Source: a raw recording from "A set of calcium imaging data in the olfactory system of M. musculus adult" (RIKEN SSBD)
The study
The authors use in vivo two-photon GCaMP imaging at several stages of the adult mouse olfactory system to compare activity during nasal airflow (natural breathing, artificial sniffing or continuous flow) and during odors at several dilutions.

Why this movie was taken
It is the blank (no odor, inferred from the file name) of a concentration series with octylamine and 'Pna' (probably phenethylamine). The mouse is alive and tracheotomized, with artificial sniffing at one cycle per 0.6 s (inferred). GCaMP3 (brighter when calcium rises) is in mitral/tufted cells; the strip probably shows their dendrites in glomeruli (inferred). Both panels show the same 509 x 24 µm strip, 0.66 µm per pixel. Top: fluorescence in gray. Bottom: dF/F against the mean of 48-53 s, blurred by 4 µm; black no change, red +30%, yellow +80%, white +150% or more, blue -25%, cyan -50%. 207 frames, 0.106 s apart, each the mean of 3 scans, cover 48.0-69.8 s of a 73 s recording. No stimulus or breathing trace exists; odor onset in the odor trials is inferred at about 55 s. Motion and bleaching are uncorrected, so shifts or drift can mimic signal.

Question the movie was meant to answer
With artificial sniffing but no odor, does fluorescence in the strip change over time, and if so where and when?

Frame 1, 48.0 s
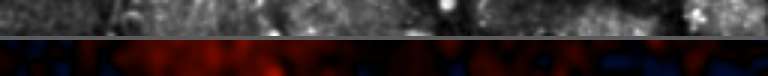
The strip probably crosses several glomeruli of the olfactory bulb, where mitral and tufted cells spread their apical dendritic tufts. Each glomerulus gathers axons from sensory neurons expressing one odorant receptor. Those axons release glutamate onto the tufts, while periglomerular and short-axon cells restrain both sides of the synapse. Depolarization and spikes that spread back into the tufts let calcium in, and GCaMP3 brightens, reporting this with a lag and a slow decay.

Air alone can also drive the system: other work shows that many olfactory sensory neurons respond to mechanical pressure, so sniffing can pace some glomeruli without odor. Because the mouse is tracheotomized, nasal flow is set by the artificial sniff rather than by its own breathing. This blank trial tests how much activity that flow, or the bulb's own network, produces.

At this moment the dendrites hold resting fluorescence in textured neuropil patches separated by dim gaps, with a few compact bright spots that could be cell bodies. One stretch about 100 µm wide, roughly glomerulus-sized, sits modestly above its 48–53 s mean, while the rest stays near baseline. Its mitral/tufted tufts may be in a high phase of a sniff-locked or slower rhythm, but one frame cannot separate that from drift.

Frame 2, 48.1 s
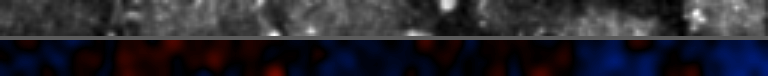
The mitral/tufted dendrites lose a little GCaMP3 signal across most of the strip within a single 0.1 s step. The glomerulus-sized stretch that was raised keeps only patches of weak elevation, while the tufts at the opposite end and a neighbouring patch slip modestly below their 48–53 s mean.

A shared fall could be the trough of a sniff-locked rhythm, with receptor-neuron input waning between air pulses and calcium being pumped out of the tufts. The step is only about 5% of the signal, and slow GCaMP-type indicators decay at about 1–5 per second (PMC4630588), so a partial fall this fast is possible if the tufts still held calcium from an earlier pulse. Sideways brain movement is an unlikely cause, because the structures keep their places to well under a micrometre; a slight focus shift cannot be excluded.

The earlier stretch still sits above its surroundings, so it may hold a real local calcium elevation beneath that common change. One step cannot establish a rhythm; recurrence near 0.6 s would favour airflow drive, though sniff-linked focus change could repeat too.

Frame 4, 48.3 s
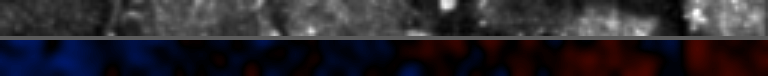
The mitral/tufted tufts in two neighbouring neuropil patches, at the end of the strip that had dipped, now brighten together. They stay below their mean until 48.2 s, then rise modestly above it within about 0.1 s, while the dim gap between them does not. The stretch raised at 48.0 s has meanwhile sunk to or just below baseline, and the tufts beyond it remain low.

The strip is therefore no longer changing in unison, so the shared dip noted earlier cannot be the whole story. A fresh volley of receptor-neuron glutamate could depolarize these tufts and let calcium in; GCaMP3 can rise this quickly, although it decays more slowly. Other work shows that glomeruli can prefer different sniff phases, which would suit one group rising as another falls. The compact bright spots barely move, arguing against a large sideways shift, but a slight focal tilt could still produce opposite changes at the two ends. Repetition near 0.6 s remains untested.

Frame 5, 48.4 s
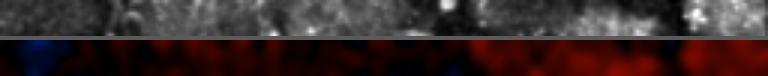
The mitral/tufted tufts in the two leading patches keep gaining calcium. Their GCaMP3 signal climbs for a second 0.1 s step, to roughly 10% above the mean and about 15% in the brightest neuropil, and now fills more of each patch, while the gap between them stays near baseline. A rise confined to neuropil is what continuing glutamate release from receptor neurons would produce, probably reinforced by excitation among tufts sharing a glomerulus.

The rest of the strip now follows: the stretch raised at 48.0 s returns slightly above baseline, and the far-end tufts recover, leaving only a small patch clearly below it. This weakens my suggestion of opposing sniff phases; a shared upswing with different onset times or strengths fits better. One air pulse could recruit glomeruli this way, since receptor neurons differ in mechanical sensitivity and local inhibition can delay weaker ones. The weak, broad component could still be a focus shift, and a sniff period remains unproven.

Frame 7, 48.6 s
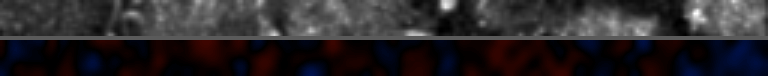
The mitral/tufted tufts in the two leading patches lose their calcium signal almost as fast as they gained it. GCaMP3 is already falling at 48.5 s, and by 48.6 s one patch is back near its mean and the end patch is slightly below. A glomerulus-sized stretch farther along, probably the one raised at 48.0 s, instead reaches its modest high at 48.5 s before fading too, leaving only a weak mosaic close to flicker.

A brief air-driven volley of glutamate, cut short by periglomerular inhibition, could produce such staggered peaks. Inhibition can stop calcium entry, but it cannot hurry calcium off the indicator. The fall of about 10% in 0.2 s is nevertheless compatible with GCaMP3 if the tufts hold some calcium throughout the cycle, so that each pulse adds a ripple to a standing level; a dip below the mean is then simply the low half of the ripple. A slight focus change could add to it. The middle stretch's highs, about 0.5 s apart, are compatible with sniff pacing, but one repeat proves little.

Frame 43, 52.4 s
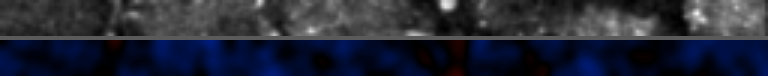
The glomerular network still swings through a brief rise and fall, with no clear shift in its resting state. The same two neuropil patches rise first again, from below their mean at 51.8 s to about 7–10% above it at 52.0 s. The tufts at the opposite end peak about 0.1 s later, as the end patch returns to its mean, and by 52.4 s nearly the whole strip is low.

Every cycle between 48.6 and 52.4 s repeats at about 0.6 s, the period set by the artificial sniff, so air-driven receptor-neuron input is the likely pacemaker; the mouse's own breathing would hardly match it so closely. The odor trials of this series show the same rhythm before odor, and there a glomerulus that odor suppresses largely loses its ripple while the end patch beside it keeps cycling. Brain pulsation alone should not stop in one glomerulus, so much of the swing is probably calcium. Glomeruli probably differ in mechanical sensitivity or inhibition, giving each its own latency, although some focus movement in step with the sniff remains possible.

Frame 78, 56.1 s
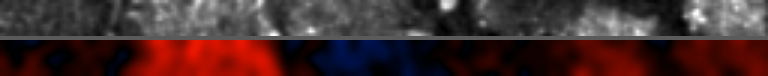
The mitral/tufted tufts of one glomerulus-sized domain, about 90 µm wide, now take up far more calcium than in any swing noted so far. GCaMP3 there is slightly below its mean at 55.9 s, near it at 56.0 s and about 24% above it by 56.1 s, reaching 30% in places. The rise fills the neuropil between two dim gaps, and the adjoining patch stays slightly below its mean. With structures keeping their places, this sharp border is hard to explain by motion and favours synchronous excitation within one glomerulus.

The two leading patches keep their rhythm, high near 55.6 s, low by 55.9 s and rising again now, while the newly active domain barely rose in that previous cycle. The sniff itself therefore persists, and something has been added to it. Its onset, about 1 s after the inferred odor time and 0.5–1 s later than the first responses in the odor trials sampled, suggests that switching to the blank line changed airflow or carried residual odor or solvent vapor to sensitive receptor neurons. A spontaneous network burst remains possible; recurrence with later sniffs would favour a stimulus.

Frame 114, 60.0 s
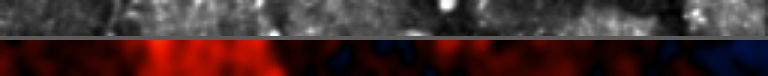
The glomerulus-sized domain that lit up at 56.1 s is still engaged, and its activity has followed every sniff since. Its mitral/tufted tufts peak about 39% above their mean at 56.3 s and rise again about every 0.6 s, but each peak tends to be lower, down to about 24% at 59.8 s, and the troughs sink from 15% to about 5%. Renewal with every air pulse weakens the idea of a single spontaneous burst and favours receptor-neuron input from altered flow or residual odor. The decline suggests adapting receptor neurons or growing periglomerular inhibition.

Even at its trough the domain stays above its mean and above both neighbours, whereas at 55.9 s it was below, so calcium entry probably resumes before GCaMP3 has fully decayed.

The added drive is selective but not confined to this domain. The far-end tufts join only its first burst, reaching about 17% at 56.4 s. One compact bright spot, probably a cell body, gains signal from 56.6 s, stands about 25% up near 57.5 s and keeps roughly half of that at 60.0 s; it does not move, so this is probably calcium in a tufted cell. The inner leading patch also swings higher, to about 15% near 57 s, while still turning upward before the domain.

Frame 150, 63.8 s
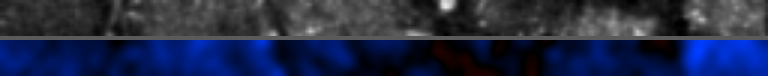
The glomerulus-sized domain has lost its added drive, and its calcium now sits below the 48–53 s mean. Its mitral/tufted tufts kept peaking with each sniff, from about 23% at 60.5 s to 14% at 62.3 s, and then the next peak, due near 62.9 s, failed to clear the mean. From 63.1 to 63.8 s they stay roughly 6–12% below it, even near 63.4 s, when another peak is due, so this is more than a sniff trough. The compact bright spot loses most of its extra signal over the same second or so.

The sniff rhythm survives elsewhere: the inner leading patch rises to about 8% above its mean near 63.3–63.4 s and falls again. The end patch swings about as widely as before, but its whole range has slid downward since about 60 s, and now runs from about 20% below its mean to only near it.

The raised state lasted about 6.3 s, close to the 6 s or so that responses last in the odor trials, which fits an altered flow or residual odor that has ended. The undershoot could reflect adapted receptor neurons releasing less glutamate, or lingering periglomerular inhibition. Uniform bleaching fits poorly, because middle patches still reach their mean, but uneven focus drift could deepen the low level, which includes the far-end tufts.

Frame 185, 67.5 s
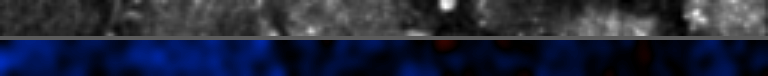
The glomerulus that had gained extra drive has settled back into the ordinary sniff rhythm without regaining it. Across the latest cycle its mitral/tufted tufts move only between about 12% and 4% below their mean, weakly highest near 67.0–67.1 s, so calcium entry may still be paced, but nothing like the earlier large peaks returns.

The network around it keeps cycling. The end patch climbs to its mean at 66.9 s, falls about 18% below by 67.4 s and is recovering at 67.5 s, again about 0.6 s. The middle tufts peak slightly later, near 67.0 s, and the far-end tufts reach their mean only near 67.1 s. Differing mechanical sensitivity or inhibition could set these latencies. The delay is nearly constant within the once-boosted domain and changes sharply at its border with the middle tufts, which suits glomerulus-specific timing better than a smooth tilt of the tissue.

The undershoot, still present almost 4 s later, is clearest in the once-boosted domain and stops at the same border. The odor trials leave this domain 5–8% low too, so a lasting local loss of drive or lingering inhibition is likely. The end patch's low range does not recur consistently there, so local focus drift may explain it. The inner leading patch's peak has also shrunk, from about 8% to 1%.

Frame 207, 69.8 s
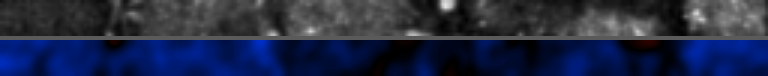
The glomeruli complete another sniff cycle, with no sign of renewed extra drive. The end patch's mitral/tufted tufts climb from nearly 20% below their mean at 69.1 s to their mean at 69.4 s. They sink again by 69.7 s and start recovering at 69.8 s, while the inner leading patch peaks with them. The middle tufts stay slightly raised through 69.5 s, and the formerly boosted domain and far-end tufts are weakly highest near 69.5–69.6 s. The order is the one seen before any extra drive, which suits glomerulus-specific latencies to receptor-neuron input; a small focus change with each sniff could still add to it.

Uniform bleaching is not the cause of the low levels, because the inner leading and middle tufts still rise about 5% above their means near 68.7 s. The boosted domain never quite reaches its own, so reduced drive or lingering inhibition fits better, with local focus drift as the alternative. Without odor, then, the strip shows a persistent sniff-paced rhythm plus one transient, mainly local gain in activity, probably from changed airflow or residual odor.

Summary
Receptor neurons activated by odor or by air pressure release glutamate onto mitral/tufted tufts in glomeruli. Calcium then enters the tufts and GCaMP3 brightens, while local interneurons limit the response. In this blank trial most neuropil swung by a few to about 10% either side of its local level, at 0.6 s per cycle throughout, matching the inferred sniff. The two leading patches peaked first, the middle tufts about 0.07 s later, and the middle domain and far end about 0.1 s later.

One domain about 90 µm wide departed from this. Its calcium jumped from 56.1 s to about 39% above its mean at 56.3 s, then rose with every sniff, with peaks falling to 24% by 59.8 s and 14% at 62.3 s. A compact spot, probably a cell body, gained signal from 56.6 s, the far-end tufts joined the first burst only, and the inner leading patch swung higher. By 62.7 s the domain was below its mean, where it stayed. The end patch kept cycling, but its range slid downward from about 60 to 64 s. Air-driven input probably explains much of the rhythm: sideways movement in step with it is below about 0.1 µm, and in odor trials a suppressed glomerulus largely loses its ripple while the end patch keeps cycling.

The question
Yes, fluorescence changes without odor, in two ways. Nearly the whole strip fluctuates, most clearly in the end patch, about every 0.6 s from 48.0 to 69.8 s (compare 48.4 with 52.4 s). One glomerulus-sized domain also gains signal at 56.1 s, holds it at 60.0 s and loses it after 62.3 s, and much of the strip is lower at 63.8 and 69.8 s. The movie answers where and when clearly, but the cause only partly. Without a sniff trace or focus tracking, a small focus change cannot be ruled out, and nothing reports what the blank line delivered. The sharply bordered rise, renewed over eleven sniffs, is the best evidence of real activity.

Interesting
1. One domain gains activity about 1 s after the inferred odor time for about 6.3 s, close to the odor trials' response length, and the same domain responds to 'Pna' (probably phenethylamine). Valve-linked flow, solvent or residual odor may drive a sensitive glomerulus. I am fairly confident the gain is neural and stimulus-linked, but unsure of its trigger. Repeat blanks with shifted or omitted valve switching and a cleaned line, recording flow.

2. The patches peak in a repeated order, with the clearest step in delay at one glomerular border, also in the odor trials. Glomeruli may differ in mechanical sensitivity or inhibition; tissue tilt is less likely to make such a step. Confidence is moderate. Change or stop the artificial sniff, image a calcium-insensitive red reference simultaneously, and block glutamate receptors locally.

3. The boosted domain ends about 7% below its mean, as it does, by 5–8%, in the four odor trials opened, including octylamine 1:100, where it was already low before odor ended. Lingering inhibition or less tonic input could lower its calcium; receptor-neuron adaptation after strong drive cannot be the whole reason. The end patch's drop is not consistent across those trials, so focus drift is likelier there. Confidence is low to moderate. Record longer with focus tracking, then block GABA receptors and ask whether the undershoot survives.

